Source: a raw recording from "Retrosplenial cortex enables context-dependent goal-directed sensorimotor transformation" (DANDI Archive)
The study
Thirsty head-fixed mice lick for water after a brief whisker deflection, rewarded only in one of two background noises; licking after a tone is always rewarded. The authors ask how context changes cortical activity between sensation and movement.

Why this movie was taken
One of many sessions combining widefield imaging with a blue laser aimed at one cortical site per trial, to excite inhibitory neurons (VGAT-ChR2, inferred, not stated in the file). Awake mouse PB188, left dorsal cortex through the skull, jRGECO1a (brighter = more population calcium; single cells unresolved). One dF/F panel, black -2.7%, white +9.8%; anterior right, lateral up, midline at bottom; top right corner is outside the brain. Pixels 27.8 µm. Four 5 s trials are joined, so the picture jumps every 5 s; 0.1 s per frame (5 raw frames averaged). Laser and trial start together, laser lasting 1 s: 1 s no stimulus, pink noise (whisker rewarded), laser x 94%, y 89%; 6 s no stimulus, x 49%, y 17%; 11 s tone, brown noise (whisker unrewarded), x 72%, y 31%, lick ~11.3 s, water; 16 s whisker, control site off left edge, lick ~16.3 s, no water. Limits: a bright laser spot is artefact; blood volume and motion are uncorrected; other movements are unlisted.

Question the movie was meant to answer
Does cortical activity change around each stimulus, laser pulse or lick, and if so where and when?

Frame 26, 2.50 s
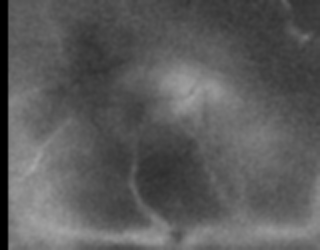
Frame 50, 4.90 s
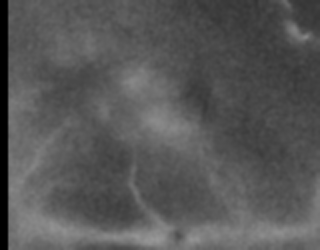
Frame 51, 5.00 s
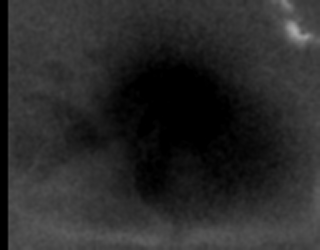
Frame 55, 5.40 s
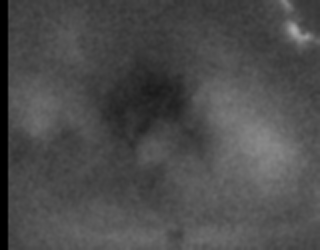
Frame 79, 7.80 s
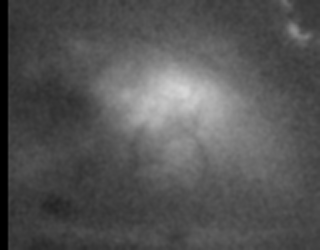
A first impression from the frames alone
Laser dips from two distant sites resemble a quiet state that also occurs without laser. Seen: the broad dip at 1.7 s with an anteromedial target and the narrower dip around 6.8 s with a lateral target share a tongue-jaw core. The laser-free dark state at 5.0 s overlaps closely with the 1.7 s dip. Related low states with frontal involvement appear at 10.0, 14.7 and 19.3 s. Direct silencing in such mice is reported to spread about 1 mm (PMC6892606), less than the distance from the first target. Inference: local inhibition may push the network into a pre-existing orofacial 'idle' mode rather than create a site-specific hole. The 6.1 s fall began before its laser, and two pulses cannot exclude coincidence.

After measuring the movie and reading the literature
Silencing different sites often quiets the mouth cortex
In 5 of 6 trials without licking, a one-second blue laser pulse on the cortex, thought to switch on inhibitory cells, was accompanied by a drop in the tongue-and-jaw area of the brain, but in only 2 of the 6 did the whole pattern closely resemble a low state that the brain also made without the laser.

What cannot be tested here comes first: four trials a movie do not give averages by target, and no face video is supplied, so whether the mouse stopped moving its mouth is unknown.

The observation itself holds. In the two laser trials without licking, tongue-jaw S1 falls to the floor of the display in the first and lies at -0.6 to -2.1% in the second. The 1.7 s map resembles 6.8 s (r = 0.86) and the laser-free frame at 5.0 s (0.74), but not 14.7 s (0.21). The second fall starts before its laser. Still, none of 115 laser-free 0.8 s windows in this movie is as low as either dip.

Other movies support a contribution from inhibition. The dip appears in 5 of 6 on-cortex no-lick trials in two mice, 0 of 7 off-cortex trials and 0 of 3 in a mouse inferred to lack ChR2. The pooled p of 0.0006 is too generous, because trials cluster in mice and movies. Within movies the arrangement is the most extreme of 48 (p = 0.021), or second after subtracting the pre-laser level.

Several measurements go against a strong reading. Recovery at laser offset is not specific within movies (7 of 48), since off-cortex trials also show large rises. Laser-free windows are equally low in three other movies, for three of four on-cortex trials there. A tone trial with the laser 1.2 mm from the region had no dip while the mouse licked. The first target of this movie shows no light spot, so its delivery is unverified.

The proposed 'idle mode' is weaker still. Laser maps match a template of spontaneous lows at 0.88 in 2 of 6 trials and at 0.13-0.58 in the other four, where nearness to the target carries more weight. One component holds over 60% of this movie's variance, so likeness is partly generic.

Could processing have made it? Per-clip baseline subtraction shifts levels between movies, but not within-movie ranks. Clipping affects 4 of 8 frames of the first dip and none of the second; five-frame averaging limits timing to 0.1 s; splices hide what came before 5.0 s. Shifts are at most 0.25 px. The excerpt is small and may not be typical.

The nearest paper is the source, which reports site-dependent widespread decreases in whisker trials and none without ChR2. Spread beyond the light is known too. What remains new is a lead: in no-lick trials tongue-jaw cortex falls with several targets. It needs session averages with jaw tracking.

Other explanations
1. Recruitment of a pre-existing 'idle' mode (reader's idea). For: template r = 0.88 in 2 of 6 trials. Against: r = 0.23, 0.58, 0.13, 0.20 in the other 4, where nearness to the target carries the larger weight in all 4; changing template threshold and mask leaves those four at 0.15-0.65 and the first two at 0.85-0.89. tjS1 is among the most variable regions, so any drop there looks familiar. That the lows are 'idle' is untested. About 15%.
2. Coincidence with spontaneous lows. For: laser-free lows at 0.8, 4.1, 5.0, 10.0, 14.7 and 19.1-19.3 s; the second fall began early; laser-free windows equally low in 3 other movies; weak offset test. Against: 0 of 115 windows in this movie, 1 of 48 within movies, circular shift p = 0.0001 over six trials. About 15%.
3. Direct spread of light or local inhibition. PMC6892606 reports spread of more than 1 mm and FS excitation to about 1.5 mm at high power. Possible for trial 2 (2.0 mm), unlikely at 4.4 mm.
4. Seeing the light, blood volume or readout artefact. Against: 0 of 7 off-cortex and 0 of 3 ChR2-negative trials; rises within about 0.1-0.2 s are fast for blood volume (established knowledge); frames interleaved with pulses. About 5%.

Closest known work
Nearest: PMC13313688 (opened, passages), same dataset: widespread, site-dependent decreases in whisker trials, absent without ChR2. Left as new: the no-stimulus trials, the tongue-jaw dip in 5 of 6 of them, and the failed generalisation of the spontaneous-low match (2 of 6).
PMC6892606 (opened, passages): VGAT-ChR2 photoinhibition spreads beyond the light through network coupling, with rebound at offset. Differs: electrophysiology around the target, not a hemisphere map.
PMC8285666 (opened, passages): tongue-jaw S1/M1 transiently suppressed after whisker stimulation in hit trials. Same region and sign; sensory-evoked, not by remote inhibition.
PMC8795561 (opened, passages): VGAT-ChR2 silencing with fMRI used to map downstream spontaneous networks. Differs in method, targets and region.
PMC8457825 and PMC5567348 (abstracts only): side effects of inactivation outside the target; stimulation triggering endogenous patterns in cultures.

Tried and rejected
Claim that release at laser offset is specific: rejected, 7 of 48 within movies. Claim that such lows never occur without laser: true only in the main movie (0 of 115) and for the RSC target (0 of 134), not elsewhere. Universal match to the spontaneous-low map: 2 of 6. 14.7 s as the same state: r = 0.21. Motion: at most 0.25 px. Disc radius 5, 8 or 14 px: same ranks. No-laser PB188 movie as a template: its PC1 correlates 0.58 with this movie's and poorly with the dips. A check ended on a formatting error; that step measure was redone. Searches 16-18, 21-23, 29 and 30 found no closer paper.

